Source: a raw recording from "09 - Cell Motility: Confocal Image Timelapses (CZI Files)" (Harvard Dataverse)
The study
Live cells with a constitutive red reporter were imaged hourly in hydrogels (3D culture inferred) in three conditions, Control, Stiff and CondMed (inferred: untreated, gel stiffening, conditioned medium), with three gels per condition, three fields per gel and four sessions. Species, cell type and gel composition are not stated.

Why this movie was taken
It is one of many routine recordings made for cell tracking: CondMed, gel 1, field 3. Both panels show one 639 µm field (10x/0.30 confocal, 1.07 µm/pixel). Left, grey: red reporter, maximum projection of 27 planes (nominal step 5.67 µm), so depth is lost. Right: the same signal in red over brightfield, middle plane only, used to track gel drift. Ten frames, 1 h apart, labelled hours 15-24; what hour 0 marks, and treatment timing and dose, are unknown. Fluorescence is lightly smoothed, gamma 0.65, and the brightest parts saturate. Drift in xy and focus is uncorrected: motion shared by the whole field is gel or stage drift, and cells may brighten or fade by entering or leaving the imaged depth. Brightfield also shows objects outside that depth. Large round outlines are unidentified.

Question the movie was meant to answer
Do labelled cells in this gel move or change shape over 9 h, beyond any drift of the whole field?

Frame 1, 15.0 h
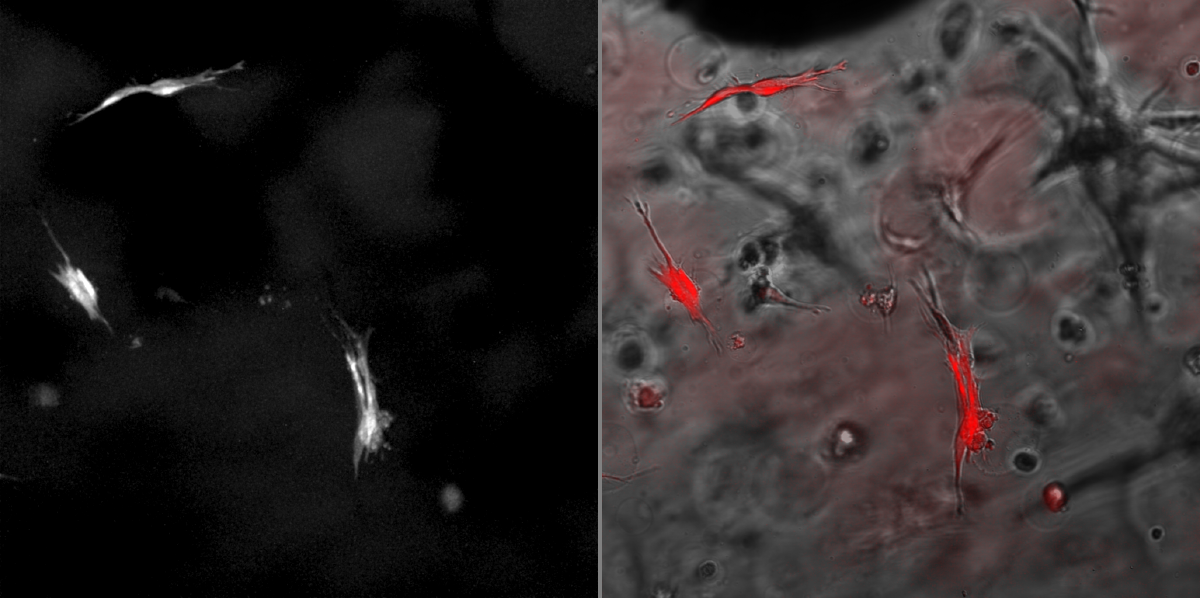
The system is a sparse population of reporter-expressing cells, apparently embedded in a hydrogel. In other 3D cultures, elongated cells advance by pushing out actin-driven protrusions, gripping the matrix through adhesions and pulling the body forward with actomyosin, often after degrading or squeezing through the mesh. Conditioned medium could shift that balance through secreted factors, but this field alone cannot show such an effect. It can show whether cells travel or remodel relative to their surroundings.

At 15 h, three strongly labelled cells are already spread and polarised, each about 140-210 µm long, so the gel evidently permits extension. The upper cell is a slender bipolar spindle with a frayed end. The left cell has a compact body, a long thin process and a shorter opposite tail. The central cell carries several parallel processes at one end and a single taper at the other, which suggests a mesenchymal, fibroblast-like habit, though the cell type is not given. Rounded, knobbly labelled material against its flank could be blebs, a neighbouring cell or cell remnants.

Weakly labelled round bodies and small clusters are probably unspread or dying cells and fragments. Brightfield adds a large branched structure with little reporter signal, possibly cells outside the imaged depth. Direction and speed cannot yet be judged.

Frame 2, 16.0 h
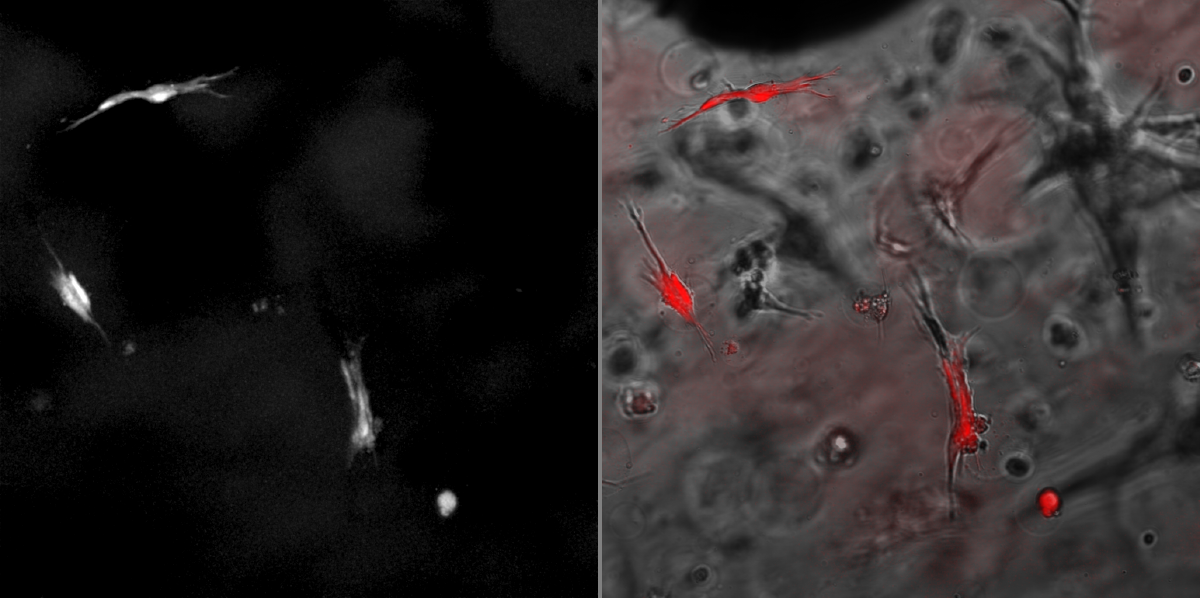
The three spread cells hold their positions in the gel over this hour. They shift together with debris and round outlines by roughly 9 µm, so the displacement is drift of the whole field and any migration is too small to separate from it. Their long axes and overall lengths also persist, which fits cells held by stable adhesions along both ends, though adhesions are not labelled. The upper cell's frayed end keeps the layout it had at 15 h, a thick bundle of strands beside one separate thin prong, so its protrusions show no clear change.

The central cell's forward processes and tail lose reporter signal, yet brightfield still shows both, so they have not retracted. A focus shift is the likelier cause, since a rounded body below and beside this cell brightens strongly while other faint objects dim or vanish. That body now matches the spread cells in brightness, so it is more likely an intact rounded cell than a fragment, though its viability is unknown.

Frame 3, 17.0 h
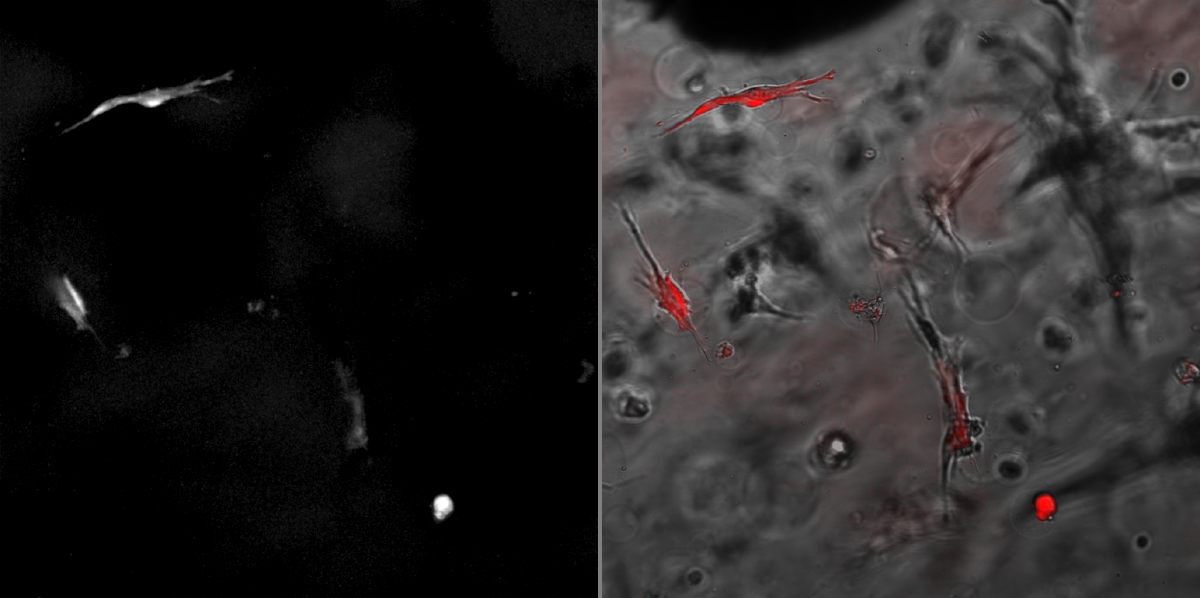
The spread cells keep their reach in the gel while their reporter fades. The upper cell's forked end is the same one it had in the two earlier hours: a thick prong carrying several strands, with a small forked tip, beside a thinner prong. Both prongs hold their length, and so does the opposite tail. The finest strands are harder to tell apart, but the outlines are also becoming broader and bright-edged, as they do when a cell moves out of focus, so merging of protrusions cannot be claimed. All three cells shift with the debris by about 7 µm, so no net migration is evident.

The central cell loses much more reporter signal and the left cell's long process fades, yet both remain outlined in brightfield, so neither has retracted. The rounded cell becomes still brighter and stays unspread, and a second rounded cell at the field's edge gains reporter as it drifts into view. Opposite changes in different cells favour a changing depth over bleaching of the whole field. Leakage of reporter from a failing cell is possible but nothing here points to it.

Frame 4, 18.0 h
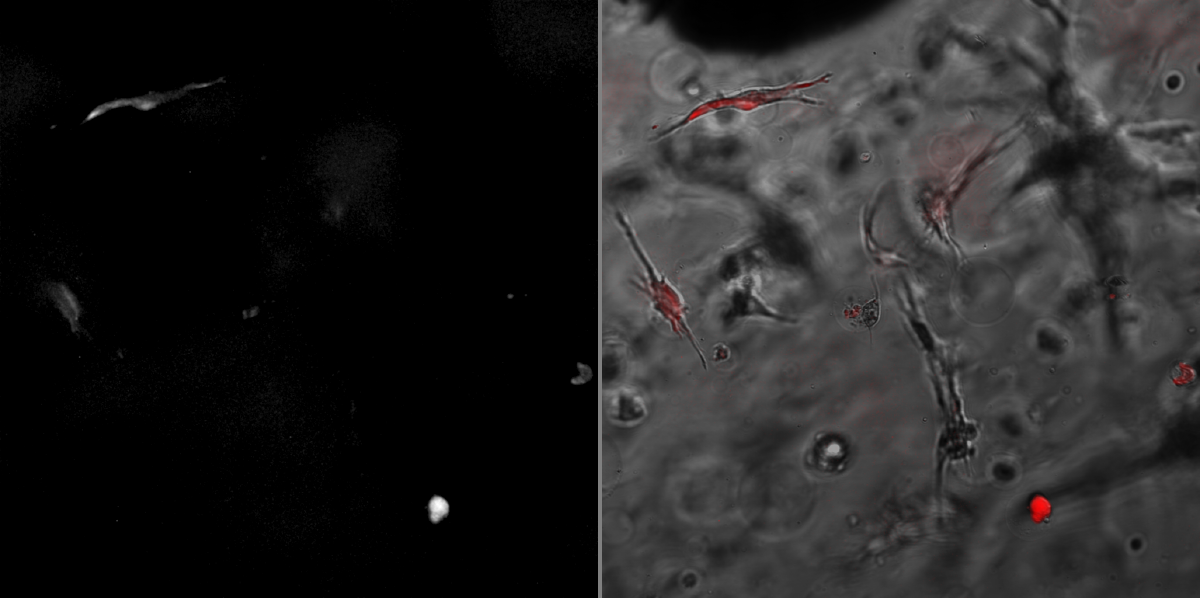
The spread cells keep their elongated architecture while losing reporter signal. The central cell has almost none left, yet its processes, tail and knobbly flank material stay visible in brightfield. The left cell's body dims, and the upper cell's far tail and thinner prong drop out of the projection although brightfield still shows both. None of these is a retraction, and the two-pronged end persists.

A shift in depth is the best explanation. The spread cells still look bold in brightfield, but their processes are thicker and fringed and their finest strands are gone, which is how a cell looks just out of focus. The projection seems to pick up only cells near the sharp plane, more narrowly than its nominal depth suggests. The weak haze of the field also fades, and cells in other fields at the same labelled hours, including an untreated one, dim modestly without vanishing, so weaker overall signal probably adds to the loss. No cell collapses or blebs anew, so there is no sign of death. The rounded cell stays bright, though saturation could hide modest loss.

The cells shift with debris by about 6 µm, so no migration is evident.

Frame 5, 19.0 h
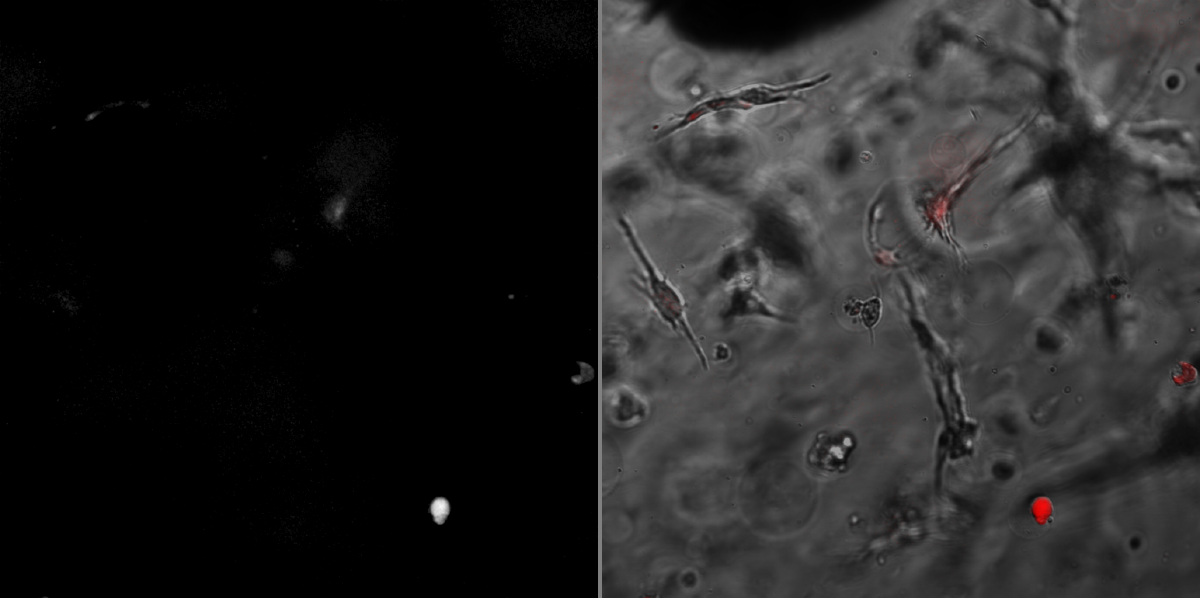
The spread cells keep their shape and position while the upper cell abruptly loses most of its reporter, leaving a few patches along its body. The left cell keeps only a trace in its body. Both are still well outlined in brightfield, with nearly unchanged reach and almost no drift this hour, so neither has rounded up or migrated. The upper cell's thinner prong looks shorter, which could be slight withdrawal or part of it leaving focus.

A process-bearing cell above the central one becomes sharper in brightfield and slightly clearer in reporter, as does a cell body curved along a round outline beside it. Over the same hours the outlines of the spread cells have steadily thickened and lost fine detail. The imaged depth is therefore passing from one set of cells to another, on top of a general low in signal that cells in other fields share at this hour. Loss of reporter from the spread cells themselves need not be invoked, and their viability is not put in doubt by it.

The small cluster beside the central cell loses its remaining reporter and now looks compact and two-lobed, and its fading upper thread has probably left focus. The granular body lower in the gel shows a second bright lobe, perhaps a bleb or a part newly in focus.

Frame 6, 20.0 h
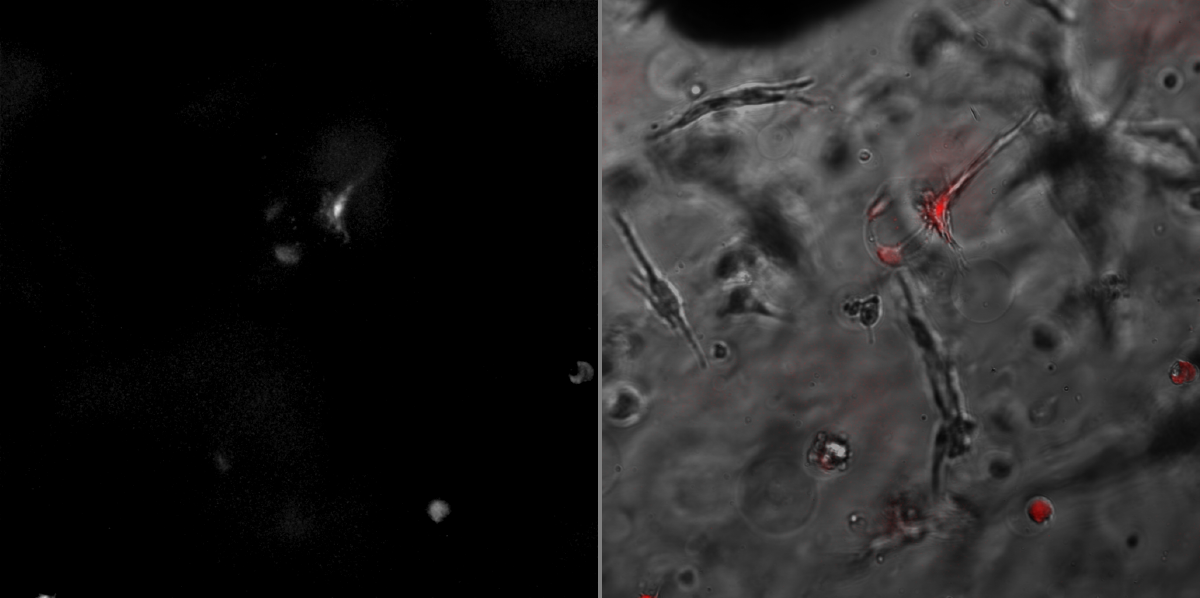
The upper cell draws in one arm of its forked end. The main prong's tip sits nearly 20 µm farther back after allowing for less than 2 µm of drift, while the thinner prong again shows as a separate strand of its earlier length and the far tail holds. That fits local withdrawal of one protrusion while another keeps its grip, probably by actomyosin contraction after adhesion release, although tilt or focus could account for part of it. The left and central cells hold their shape, and no cell body clearly migrates.

All three spread cells now show almost no reporter, yet they remain outlined, increasingly blurred. Meanwhile the process-bearing cell brightens along its body and fine processes, and reporter appears at two places along the neighbouring round outline, perhaps one cell wrapped around it or two cells. Sharpening of these cells in brightfield and blurring of the spread ones favour depth change over new expression, and the same shift can account for most of the spread cells' loss.

The rounded cell dims and its small lower bulge loses reporter; the cell's outline is also blurring, so this is more likely loss of focus than retraction of a bleb.

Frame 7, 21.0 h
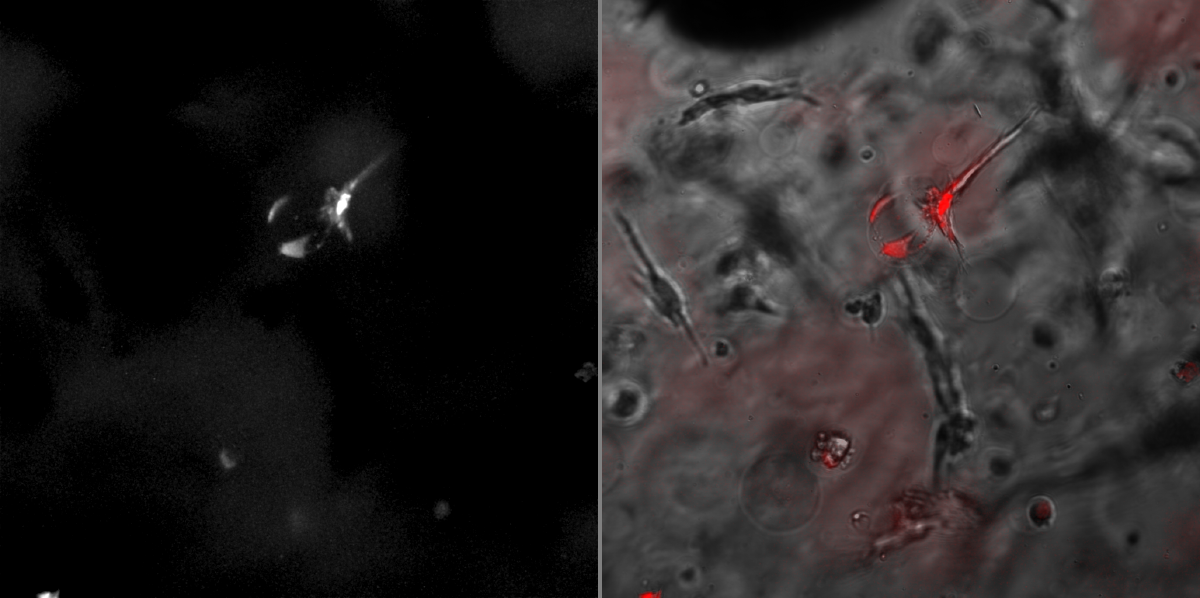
The upper cell shortens from both ends. Its far tail ends roughly 35 µm closer to the body after allowing for about 2 µm of field drift, and its main prong appears drawn in by nearly 20 µm more, while the thinner prong keeps its reach as a bent tip. The visible cell goes from about 200 µm long at 19 h to about 150 µm. Fibroblasts are known to retract a narrow tail abruptly (PMC10881163), and in synthetic gels dermal fibroblasts contract the body and release the rear as one step of migration (PMC3857815). This body has not clearly advanced, so the movie shows shortening rather than migration. A particle beside the tail blurs in the same hour, so tilt out of the sharp plane could mimic part of it. The left and central cells keep their lengths.

The process-bearing cell again brightens, and the bodies on the neighbouring round outline resolve into a thin crescent and a wedge with fine extensions toward that cell. No link joins crescent and wedge, so two cells moulded to a curved surface now seem likelier than one.

The rounded cell fades sharply as its outline blurs, and it has probably left the imaged depth. The broad haze that returns across the field is not evidence of new cells: it also appears in other fields at this hour, and blurred cells and structures stand out dark against it.

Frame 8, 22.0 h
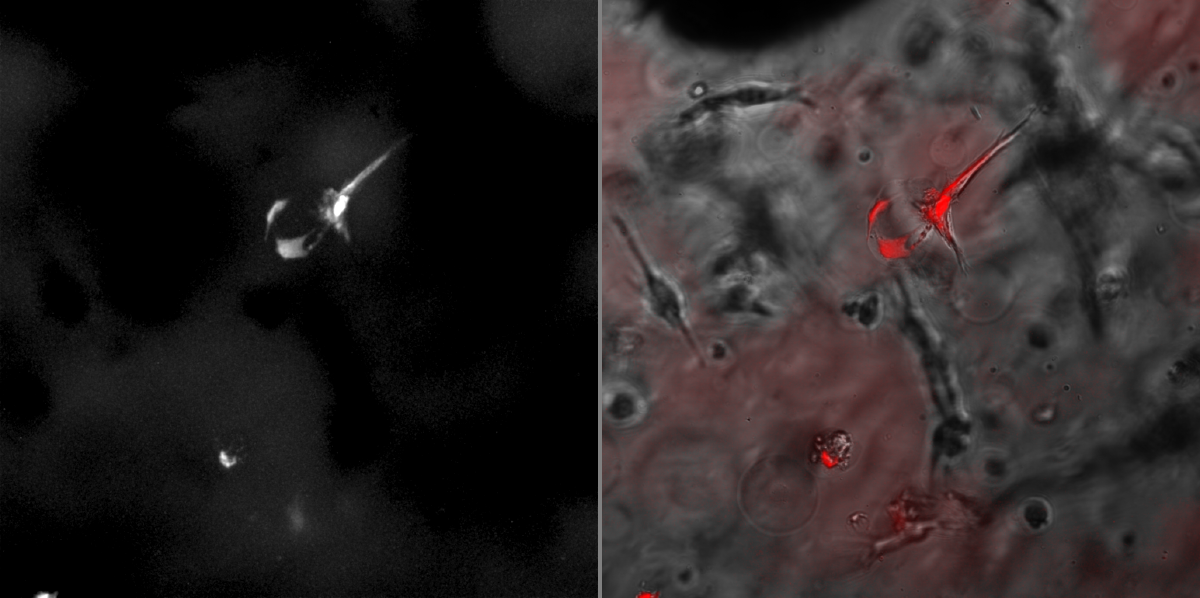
The process-bearing cell holds its shape while more of it comes into the imaged depth. Reporter now runs much farther along its long process, whose brightfield length barely changes, so this is probably not new outgrowth. Part of the brightening is general, because in-focus cells in other fields also brighten at this hour. The crescent and wedge on the neighbouring round outline thicken and now nearly join along its rim. That weakens my preference for two cells at 21 h: one cell wrapped around a curved surface is again plausible. A beaded strand runs from the wedge toward the process-bearing cell, but contact is unproven.

The three spread cells show no clear migration beyond about 3 µm of shared drift. The upper cell's shortened tail does not re-extend, its main prong is reduced to a stub, and its body looks more spindle-like. The left cell keeps its length, and its outline only blurs further, so no contraction can be read from it.

The rounded cell loses its remaining visible reporter yet stays outlined. A granular, knobbly body nearby brightens on one side only, perhaps a dying, blebbed cell, though depth could explain the brightening.

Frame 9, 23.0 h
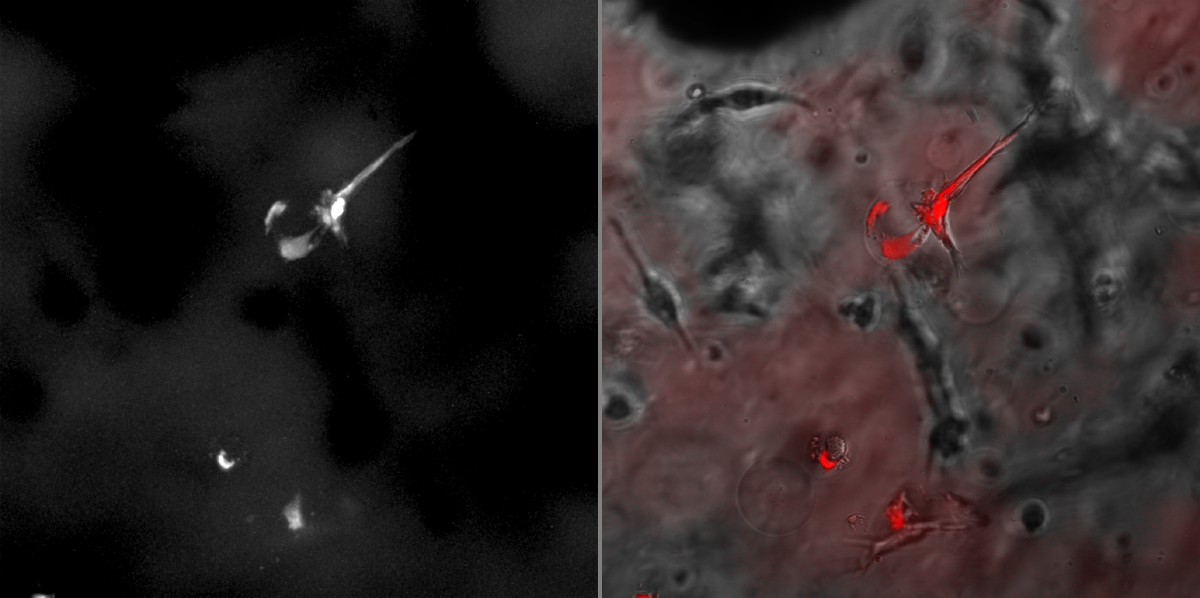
The process-bearing cell keeps its reach and anchorage while its reporter fills out slightly farther along the long process. That process ends in the same place in brightfield, so this is again fuller sampling of the cell, not outgrowth. Short spikes stand out more clearly around its body, probably actin-rich protrusions probing the matrix, though sharper focus could reveal existing ones.

The wedge and crescent remain separated on the round outline, so one cell or two is still open. The strand from the wedge now looks continuous with the process-bearing cell's body, but this could be overlap rather than contact.

Lower in the gel, a branched, spread cell sharpens and brightens in one part as the central cell blurs, supporting a continuing depth change. The granular body shows reporter as a curved rim, perhaps confined to the edge of a dying cell.

The upper and left cells remain elongated. The upper cell's main prong can no longer be made out and its thinner prong remains; both cells' bodies look thicker, but they are now well out of focus, so neither contraction nor further retraction can be claimed. About 3-4 µm of shared drift accounts for most of their displacement, so no migration is evident.

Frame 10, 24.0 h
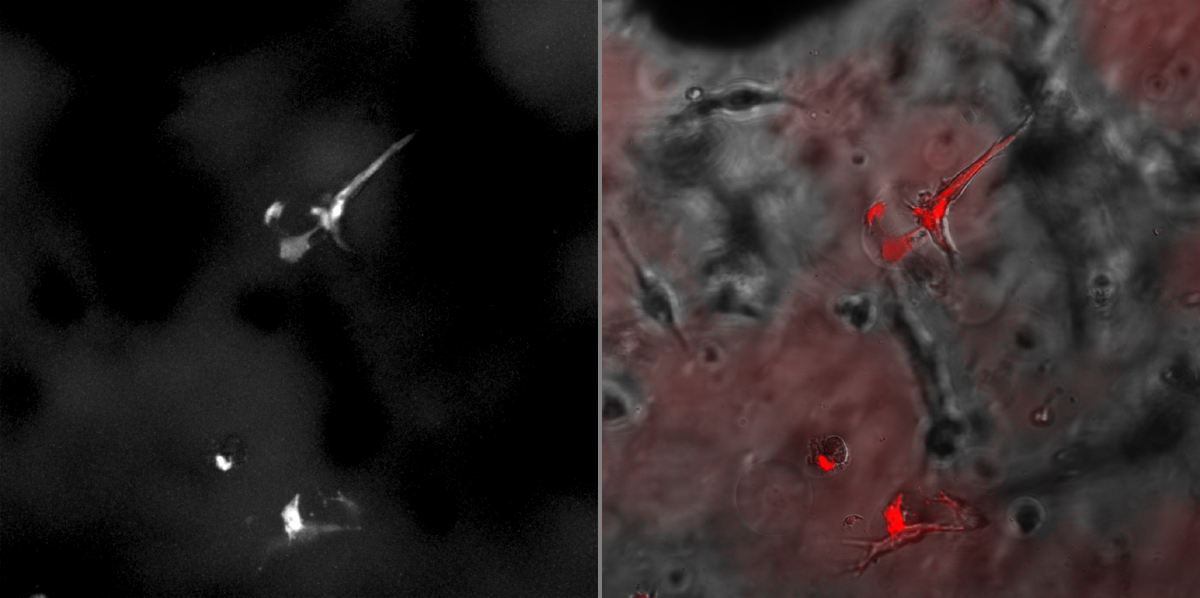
The branched lower cell lights up strongly, and reporter now fills several of its slender processes. Those processes were already outlined at 23 h, so this is mainly fuller sampling of a spread cell, not new outgrowth.

The process-bearing cell stays anchored, with its long process ending within a few micrometres of its drift-corrected position. Its body signal becomes patchier and its knobbly flank loses reporter, which could be local protrusion remodelling or focus. A thin labelled strand now runs from the wedge to its body. This strengthens the case for contact, or even one continuous cell, though overlap remains possible. The crescent shortens and its gap from the wedge widens, again slightly favouring separate cells.

The granular body keeps reporter only as a compact cap, so its viability remains doubtful.

The upper and left cells stay elongated but blurred. Across 9 h, no cell body clearly migrates beyond shared drift. The best evidence for movement is the upper cell's shortening at 20-21 h, when the main prong and then the tail drew in. The spread cells' reporter loss is best read as their leaving the imaged depth, since they blurred as they faded and the cells now bright sharpened as they appeared.

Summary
The gel holds spread, mesenchymal-looking cells alongside rounded and granular ones. In other 3D cultures, such elongated cells grip the matrix through adhesions and balance actin-driven protrusion against actomyosin contraction. Neither mechanism is labelled here.

From 15 to 19 h, three spread cells kept their elongated forms while losing nearly all visible reporter. The upper cell's forked end was present throughout. It then remodelled most: its main prong drew back nearly 20 µm at 20 h and about as much again at 21 h, when its far tail also ended about 35 µm closer to the body. The visible cell shortened from about 200 to 150 µm, without clear advance.

From 19 h, a process-bearing cell and labelled cell material on a round outline brightened, followed by a branched lower cell, strongly at 24 h. Their outlines preceded the signal and sharpened with it, while the earlier cells blurred as they faded. The imaged depth therefore moved from one layer of cells to another. A general change in signal adds to this: haze fell to a low near 19 h and then rose, as it also did in the control, stiffened and other conditioned-medium fields examined.

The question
The movie answers this partly. No labelled cell body clearly migrates over 9 h: cells and debris shift together, by roughly 30 µm net. Residual shifts are about 10 µm or less for the three spread cells and the process-bearing cell, and up to about 18 µm for the granular and branched ones. They build up slowly and resemble one another among objects that come into focus late, so gel deformation or tilt is likelier than migration. Slow migration is not excluded.

Shape change is better supported. The upper cell's shortening at 20-21 h is the strongest case, but it rests on brightfield alone and could partly be tilt. The left cell kept its length, and the changes in its outline can be explained by focus. Reporter changes do not by themselves show outgrowth. One field cannot reveal an effect of conditioned medium.

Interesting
1. The upper cell shortened from both ends within about two hours while its body and thinner prong stayed put. In synthetic gels, dermal fibroblasts contract the body and release the rear as steps of migration (PMC3857815), so this could be a rear release without the advance that usually goes with it. Confidence is moderate. Imaging every few minutes with actin and adhesion labels, keeping the cell in focus, would test it.

2. Labelled cell material follows a round outline as a crescent and wedge (20-24 h), and a strand links the wedge to the process-bearing cell at 24 h. Cells may be moulding to a curved gel interface and touching a neighbour. The curved arrangement is fairly clear; cell number and contact are uncertain. Membrane and nuclear dyes with high-resolution 3D imaging could resolve both.

3. A granular body shows reporter on one side at 22 h and as a compact cap at 24 h. It could be a dying cell retaining reporter in one part, or a labelled fragment attached to or engulfed by another cell. Confidence is low. Annexin V, caspase and membrane markers would test this.

